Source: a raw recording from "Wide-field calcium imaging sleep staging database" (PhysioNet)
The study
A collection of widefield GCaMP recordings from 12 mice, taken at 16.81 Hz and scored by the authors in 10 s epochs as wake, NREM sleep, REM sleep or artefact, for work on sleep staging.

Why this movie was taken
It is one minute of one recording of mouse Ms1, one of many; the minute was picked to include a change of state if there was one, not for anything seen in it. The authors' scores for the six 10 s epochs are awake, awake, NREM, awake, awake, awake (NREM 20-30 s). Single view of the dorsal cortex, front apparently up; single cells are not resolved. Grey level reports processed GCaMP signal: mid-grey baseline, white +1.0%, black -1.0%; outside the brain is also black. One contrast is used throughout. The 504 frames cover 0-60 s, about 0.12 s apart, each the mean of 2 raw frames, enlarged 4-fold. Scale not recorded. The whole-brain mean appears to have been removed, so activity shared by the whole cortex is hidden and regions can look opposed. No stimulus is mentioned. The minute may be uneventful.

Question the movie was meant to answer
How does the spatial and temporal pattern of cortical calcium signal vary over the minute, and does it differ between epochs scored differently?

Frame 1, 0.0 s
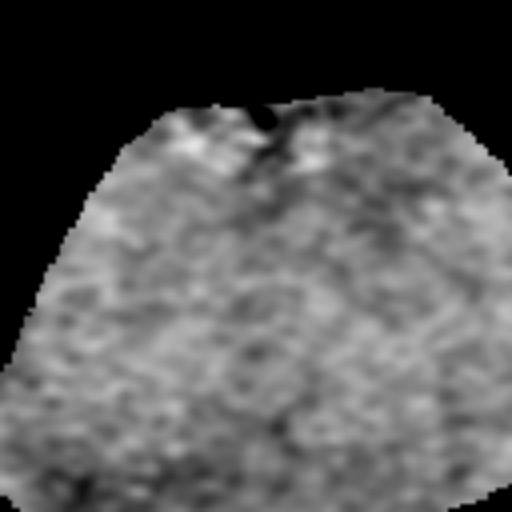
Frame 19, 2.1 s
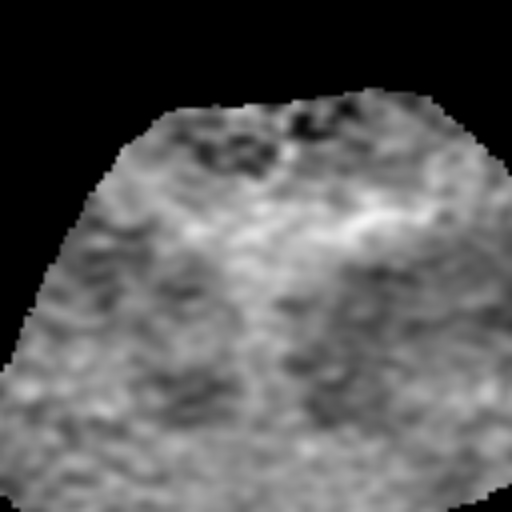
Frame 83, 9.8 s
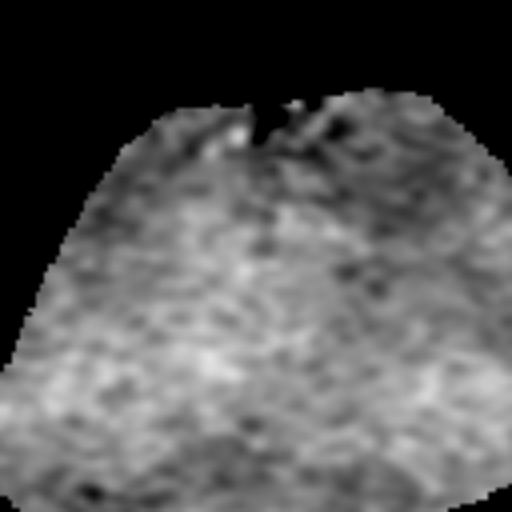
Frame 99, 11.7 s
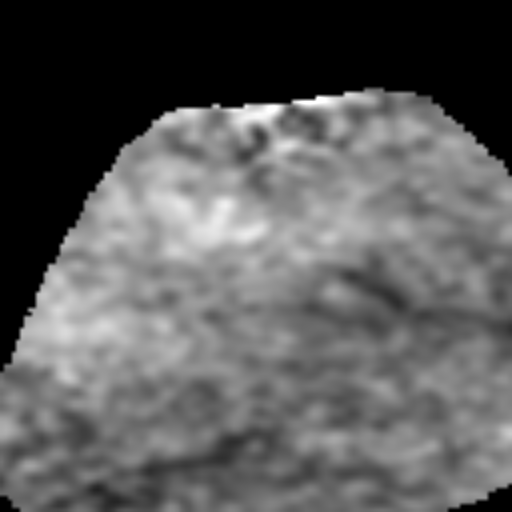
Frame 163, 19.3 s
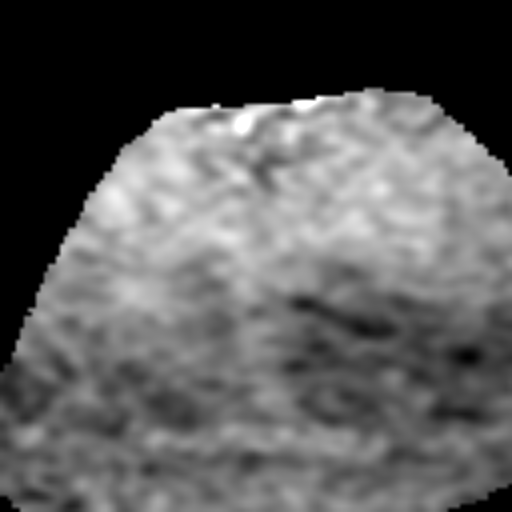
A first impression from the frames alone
The hemisphere carrying the sensory-cortex lows swaps near 24-25 s and swaps back near 53 s. Seen: up to about 22 s, lateral and posterolateral lows fall mostly in hemisphere A (2.1, 3.3, 6.8, 11.9, 13.6, 17.1, 18.7, 19.3 s). From about 25 to 52 s they fall mostly in B, while A is relatively raised (25.6, 27.3, 30.5, 33.9, 41.0, 42.7, 46.2, 51.1 s). From 53.0 s to the end they return to A (53.0, 54.6, 56.4, 58.1 s). There are exceptions: 10.3 s is mixed, 28.6 s is nearly symmetrical, and A also has a posterolateral low at 44.4-44.6 s. The notes treat each asymmetry as a local event; as a sequence they look like one slow side-to-side state. Its first switch roughly coincides with the front-back reversal, and its second with the displacement-like event at 53.4 s. A mean subtracted equally from both sides cannot reverse the sign of a left-right difference. Inference: slow alternation of local excitability or thalamic drive, lateralised whisking or posture, or slow one-sided blood signal.

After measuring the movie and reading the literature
One slow left-right signal swing, cause unproven
In one of six one-minute movies, the balance between the two halves of a mouse's cortex reversed for about 30 seconds and reversed back, but mostly one side moved and a fine, vessel-like pattern moved with it, so a blood-related, movement-related or processing effect is a better guess than hemispheres taking turns.

The two halves of a mouse cortex normally rise and fall together. The first reader saw darker lateral cortex move from one side to the other for half a minute and back. In matched mirror regions that is there, once, in 1 of 6 movies: right minus left averages -0.10% until about 22 s, +0.19% until about 53 s and -0.15% afterwards, for every midline and distance choice tried. It is slow: 75% of the difference lies below 0.1 Hz, where the sides are anticorrelated, while faster activity stays positively correlated. With change points not chosen by eye, p runs from 0.01 to 0.2 by region and null.

The sides do not truly trade places: the right swings by about 0.3%, the left by about 0.1%. The first switch is a ramp crossing zero at about 22 s; the second starts before the 53.4 s displacement.

Cause was not tested directly; that needs reflectance, raw fluorescence and video, none available. Indirectly, a fixed pattern of fine bands tracks the difference at r=0.92 (p=0.0075), still 0.80 with front activity removed, and is two to three times stronger per unit signal below 0.1 Hz than just above. That favours slow blood-volume change or slight brain shift, stronger on one side (inference). Against it, in none of the three other movies of this mouse does the leading texture pattern significantly track the left-right difference, the slow excess is missing on the right in two of them, and the pattern resembles that of fast activity, so calcium shaded by vessels remains possible.

Data preparation could also have produced part of this. Mean removal leaves a sign-changing difference if the hidden shared signal is stronger on one side (inference). Averaging two frames cannot create a 30 s swing, but a one-minute excerpt shows only one cycle of it. Right minus left also falls near 52 s of the clip in all three other movies of this mouse (p=0.038), and in the five other movies stacked (p=0.013), though the two other mice alone show nothing there and the test was chosen after the fact. Separate recordings should share no clock: timing, edge processing or coincidence.

The record has no results text, and its paper was not found. The nearest paper opened finds mostly bilateral activity, least so laterally (PMC6510533); human sleep EEG alternates between hemispheres at about 40-60 s (PMC3492490), a resemblance in timescale only. Committed view: the swing is seen; non-neural, gain or timing causes together are about 70% likely; a genuine new lateralised cortical state is unlikely.

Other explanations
1. True slow one-sided cortical activity from one-sided whisking, posture or grooming, about 20%. For: includes lateral sensory cortex; faster activity normal; texture partly like fast activity; p=0.011 against autoregressive noise. Against: 30 s offset dominated by A, texture tracking at 0.91. Untested: no behaviour record.

2. Timing or processing effect locked to the clip, about 12%, for the second switch only. For: stacked falls peak at 52.1 s in the three other Ms1 movies (p=0.038) and at 52.5 s in all five other movies, other mice included (p=0.013); the caudal strip also shares a step at 53.1 s in Ms1 (p=0.027). Against: chosen after seeing the data; individually p=0.06, 0.03, 0.02, 0.14, 0.14; the two other mice alone show nothing there; difference maps of the four Ms1 movies agree poorly (r -0.25 to 0.57); front regions share no step. Clip start times are unknown, so coincidence is open.

3. Hidden whole-brain signal leaking through unequal hemispheric gain after mean removal, about 10%. Equal subtraction does not cancel a gain difference, so the reader's argument holds only for equal gains. For: sdA 0.147 against sdB 0.110. Against: fc3 is the reverse and fc5 about equal. Untestable directly because the mean is gone.

4. Alternating local sleep or hemispheric excitability, about 5%. Against: positive run spans NREM and following awake epochs; one cycle; faster coupling stays positive.

5. Chance slow drift, remaining about 3%: scanned p 0.01-0.2.

Excluded as sole cause: field of view, mirror-axis error, saturation (about 0.1% of pixels at each end), linear drift (12% of variance).

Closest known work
Nearest: PMC6510533 (passages opened; not the source paper). Mouse widefield voltage and calcium imaging, splitting ongoing activity into (left+right)/2 and (left-right)/2; the symmetric part has most of the power at all measured frequencies, and bilaterality falls with distance from the midline. Same: method, and asymmetry greatest laterally. Differs: its calcium traces were haemodynamically corrected and temporally differentiated, and the passages read show no 30 s lateralised state. Left as new: only a single 30 s slow reversal, cause unproven.

PMC3492490 (passages opened): human sleep EEG; state-space velocity alternates between hemispheres with about 40-60 s period, mainly in REM, with shorter oscillations in all stages including wake. Same: slow left-right alternation on a similar scale. Differs: species, measure, many cycles.

PMC6284571 (passages opened): commentary on simultaneous calcium and haemodynamic imaging; vascular signal can distort the conversion of neuronal into haemodynamic patterns, and spontaneous haemodynamics can follow whisking. Nothing on side switching.

PMC11177117 (passages opened): haemoglobin absorption alters green indicator fluorescence and must be corrected. Method only.

PMC6530852, PMC10118060 (openings only): unihemispheric sleep in fur seals; two-hemisphere sleep model.

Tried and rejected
Unequal field of view or wrong midline: rejected. Linear drift: 12%. Clipping and repeated frames: negligible; all 504 frames differ, with equal differences at odd and even steps, although the brief says about 252 are distinct. Front-back reversal as the whole explanation: regressing the front region out removes 66%, 35% and 38% of the three offsets and leaves the sign pattern. Alignment with scored borders at 20 and 30 s: none at 30 s; the first crossing is about 1-2 s after the 20 s border, within smoothing and ramp uncertainty, so a loose link cannot be excluded. Raw vessel registration: not possible on processed data. My first draft treated fc8 as a repeat of the texture effect and said the slow texture excess was general; a check showed neither holds. It also said the 52 s fall was absent in the other mice; a check shows small falls there.

